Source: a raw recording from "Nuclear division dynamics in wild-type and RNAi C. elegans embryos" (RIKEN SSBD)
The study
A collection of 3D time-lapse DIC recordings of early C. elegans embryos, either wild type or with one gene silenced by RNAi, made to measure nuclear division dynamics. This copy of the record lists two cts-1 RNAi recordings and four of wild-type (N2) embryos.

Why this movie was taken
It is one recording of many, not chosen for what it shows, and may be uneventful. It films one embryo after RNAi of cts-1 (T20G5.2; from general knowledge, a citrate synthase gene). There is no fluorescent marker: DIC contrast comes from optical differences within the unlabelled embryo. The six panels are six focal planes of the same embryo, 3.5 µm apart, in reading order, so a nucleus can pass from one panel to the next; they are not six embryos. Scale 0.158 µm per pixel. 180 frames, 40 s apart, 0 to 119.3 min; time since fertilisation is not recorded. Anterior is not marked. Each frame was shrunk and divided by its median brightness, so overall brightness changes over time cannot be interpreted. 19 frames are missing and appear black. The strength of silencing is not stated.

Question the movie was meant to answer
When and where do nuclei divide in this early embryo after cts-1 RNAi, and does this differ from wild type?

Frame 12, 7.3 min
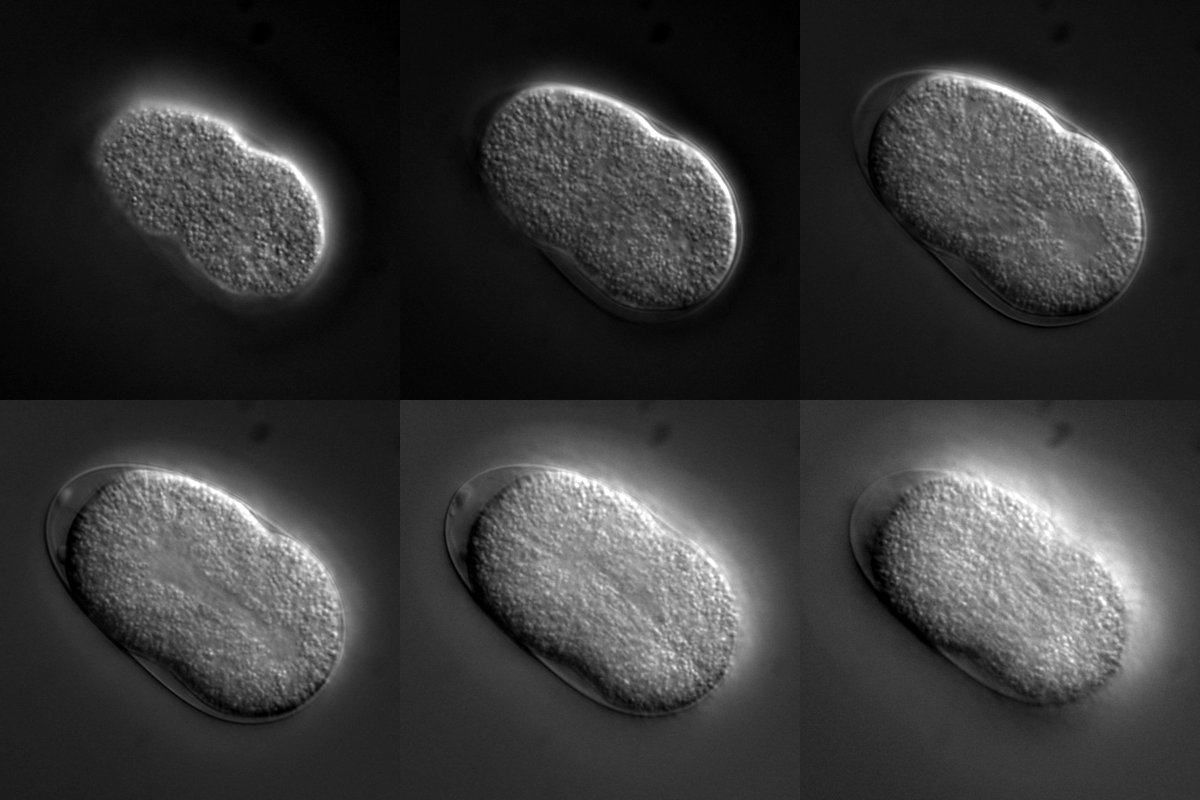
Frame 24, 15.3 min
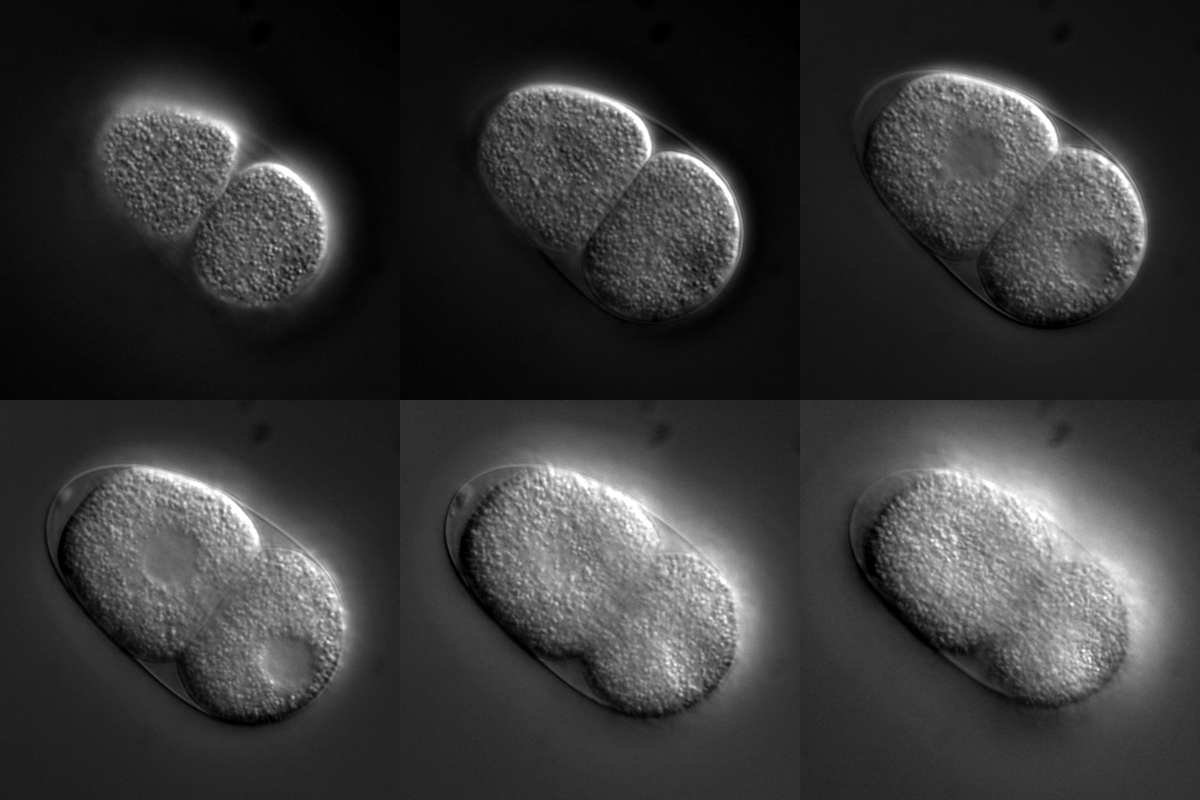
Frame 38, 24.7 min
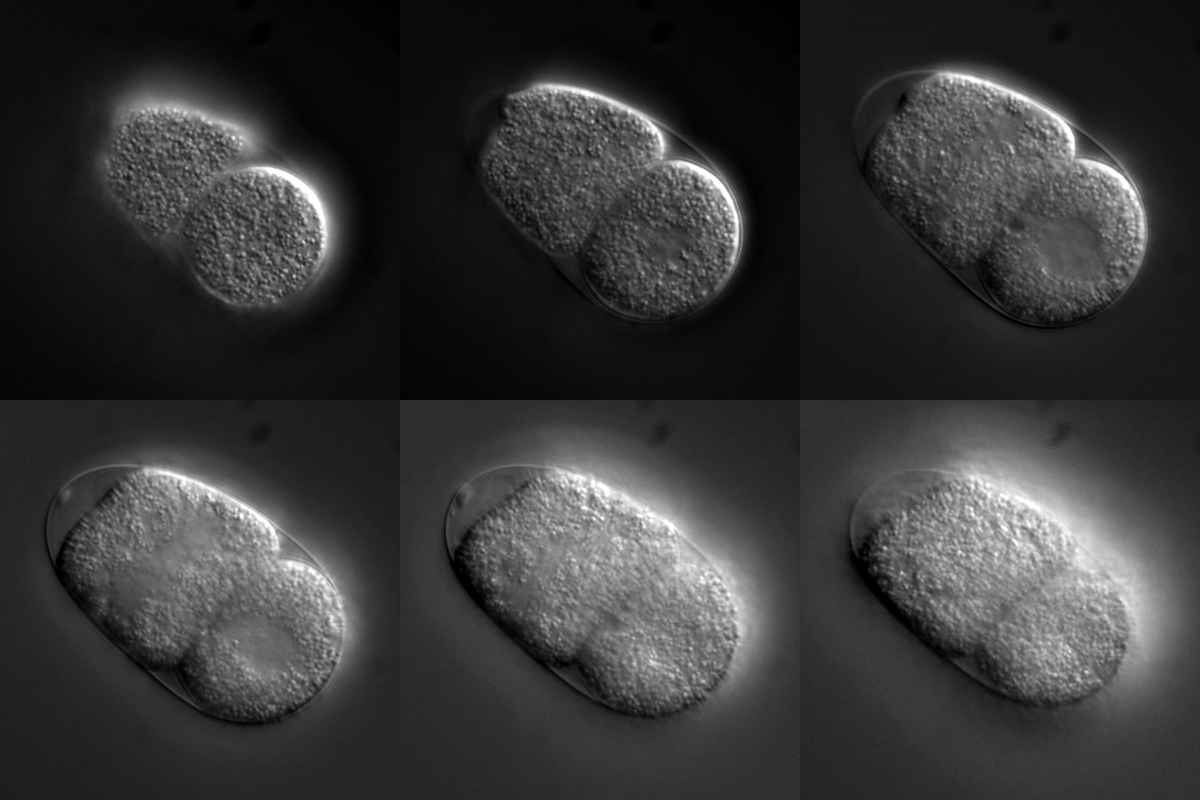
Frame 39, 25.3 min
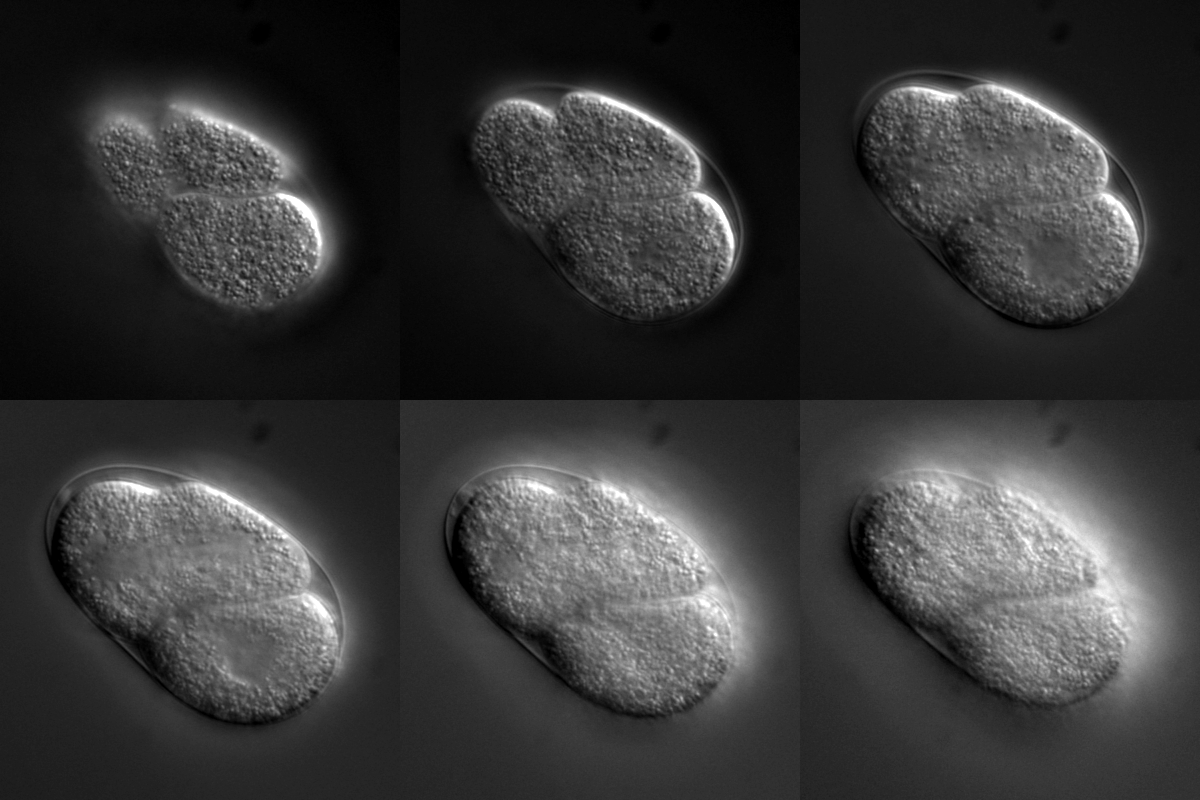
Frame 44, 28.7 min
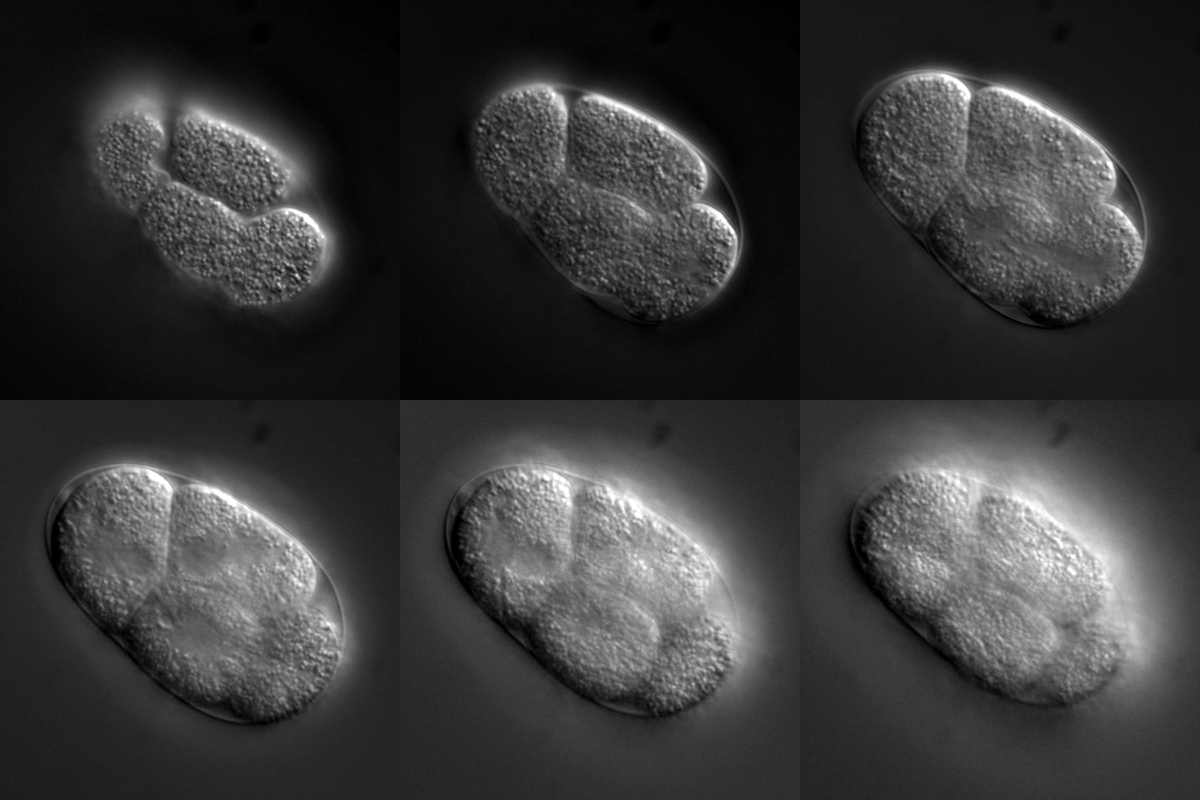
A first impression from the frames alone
AB-lineage cell cycles lengthen round by round instead of being uniformly slow. Seen: AB-lineage cleavages come about 18, 23 and 33 min apart, and none follows in at least 39 min. Recorded wild-type intervals are about 12-14, 14-15, 14-15 and 17-19 min, so the ratio rises from about 1.4 to 1.6 to 2.3; the last interval gives only a lower bound of about 2.2. Inference: a constantly low temperature should scale every round by a similar factor, so it fits poorly. A falling resource fits better, such as maternal citrate synthase, TCA intermediates, ATP or acetyl-CoA, and so does cumulative light, oxygen or compression stress. The second cts-1 RNAi embryo also drifts, more mildly (about 15, 15-17, 17-19 and 24 min), so the gene, its dose and embryo health are not separated.

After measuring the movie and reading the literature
One worm embryo's divisions slow increasingly
In one of two worm embryos treated to lower citrate synthase, successive division rounds took about 1.3, 1.6 and then 2.2 times as long as in four normal embryos, while the other treated embryo was only mildly slow; why is not known.

What cannot be tested comes first. No control-RNAi embryo, temperature log, rescue or energy sensor exists here, so neither citrate synthase nor a falling resource is shown to be the cause. The strong effect is in 1 of 2 cts-1 embryos and 0 of 4 wild types.

The timing itself is real. Early C. elegans AB cells divide in near-synchronous rounds that lengthen gently. I timed furrows by eye in six movies and compared them with a motion trace. Wild types average 13.5, 13.8, 14.8 and 17.6 min for the first four AB rounds. The main embryo takes 18.0, 22.7 and 32.6 min, and shows no further AB round for 39 min. Relative to wild type that is 1.34, 1.64 and 2.21, then a bound of >2.21. The rise is therefore demonstrated over three rounds; the fourth may have levelled off.

Image handling cannot make this. Panels are single focal planes, not projections or averages; brightness scaling does not move furrow times; all 180 frames were available apart from 19 black ones, which cost about 1 min at most. Planes span about 17.5 µm, so a single cell could divide unseen, though hardly a whole synchronous round. Times are nominal 40 s steps; I could not verify the original time stamps.

P1 and EMS were also slow, about 1.4 and 1.6 times (one event each). The first mitosis was of ordinary length, and one later AB mitosis looked long, about 6 min, without a matched control. AB nuclei remain visible at the end and posterior cells still divide, so the embryo is alive; arrest versus extreme slowing of AB is unresolved.

Several results weaken the first reader's explanation. The second cts-1 embryo is mild (1.11, 1.14, 1.22, 1.33), and by motion peaks its first interval lies within the wild-type range (14.6 versus up to 14.7 min). It is also the smallest embryo. Late loss of image motion also occurs in a wild type.

Constant cold is disfavoured: a wild type that runs 5-8% slow does so in every round. Falling temperature, stress in one unhealthy embryo, and gene-linked run-down all remain; I put the last at about 40%.

The nearest paper opened, PMC4309120, reports that ima-3 RNAi steepens the AB duration-volume exponent from 0.27 to 0.39. Assuming halved volume per round, main gives 0.43. But the same three-round fit gives only 0.03-0.08 for wild types here, so my numbers are not on the same scale as the published ones. Disproportionate lengthening after RNAi is thus a known kind of result; what is left is one cts-1 embryo, not found in a limited open-access search.

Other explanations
1. Constant low temperature: expected to multiply all rounds similarly. One slow N2 embryo (071220) has just that flat profile, 1.05-1.08 in five rounds, though its temperature is unknown. Disfavoured for main (<5%); possible for part of the second cts-1 embryo.
2. Falling temperature: predicts the same curve; no log. Not excluded (~10%).
3. Generic ill health, light, oxygen or compression stress: 4 of 4 N2 movies of equal length do not drift, but light dose and mounting are unrecorded and one sick embryo suffices. Not excluded (~30%).
4. Steeper dependence of cycle length on cell size, as in ima-3 RNAi (PMC4309120): main is not small, so reduced embryo size is not the reason. Cell volume, round number and elapsed time cannot be separated here (~10%).
5. Replication-stress checkpoint: expected to delay P1 selectively. P1 lags AB by ~3.7 min in main versus ~2.0-2.7 in three N2 (mean ~2.4); scaling by 1.34 predicts ~3.3, so any excess is within one 40 s frame. Disfavoured, not excluded (~5%).
6. Normal developmental lengthening: present in N2 (13.5 to 25 min) but removed by taking ratios. Rejected as sufficient.
7. Missing frames or scoring error: ~1 min at most against excesses of 4.5, 9 and 18 min. Rejected.

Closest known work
NEAREST OPENED: PMC4309120 (passages read). AB cycle length versus cell volume follows a power law, exponent 0.27 in wild type and 0.39 in ima-3 RNAi, with gradual elongation. Same: AB cycles lengthen abnormally steeply after an RNAi. Different: a nuclear-import gene and half-sized cells; here a metabolic gene and an ordinary-sized embryo. No passage matched ATP, metabolism, energy or mitochondria. What is left as new: this pattern in one cts-1 RNAi embryo.
PMC2265476 (passages read): RNAi defect signatures including a mitochondrial-function class; the search words cts-1 and T20G5.2 gave no passage and no timings appeared.
NOT OPENED, abstract only: PMC1343549 (anoxia reversibly arrests blastomeres); PMC5058509 (cell-type-specific replication-stress delay); PMC12785315 (citrate synthase knock-down lowers proliferation and ATP in human cell lines).
From general knowledge, unverified: genome-wide DIC RNAi screens score slow pace of development, often for mitochondrial genes.

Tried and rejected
Automatic nuclear-visibility trace: timed out, then failed to show even obvious wild-type cycles; nothing is taken from it, so interphase and mitosis shares were not measured systematically. Late fall in baseline image motion in main: a comparable fall occurs in N2 071220, so it is not evidence of energy failure. P2, MS and E timings and the second cts-1 embryo's fifth round: not scored reliably enough to use. My first estimate of the N2 P1 lag (2-2.5 min) was corrected to 2.0-2.7. A final literature search was refused.

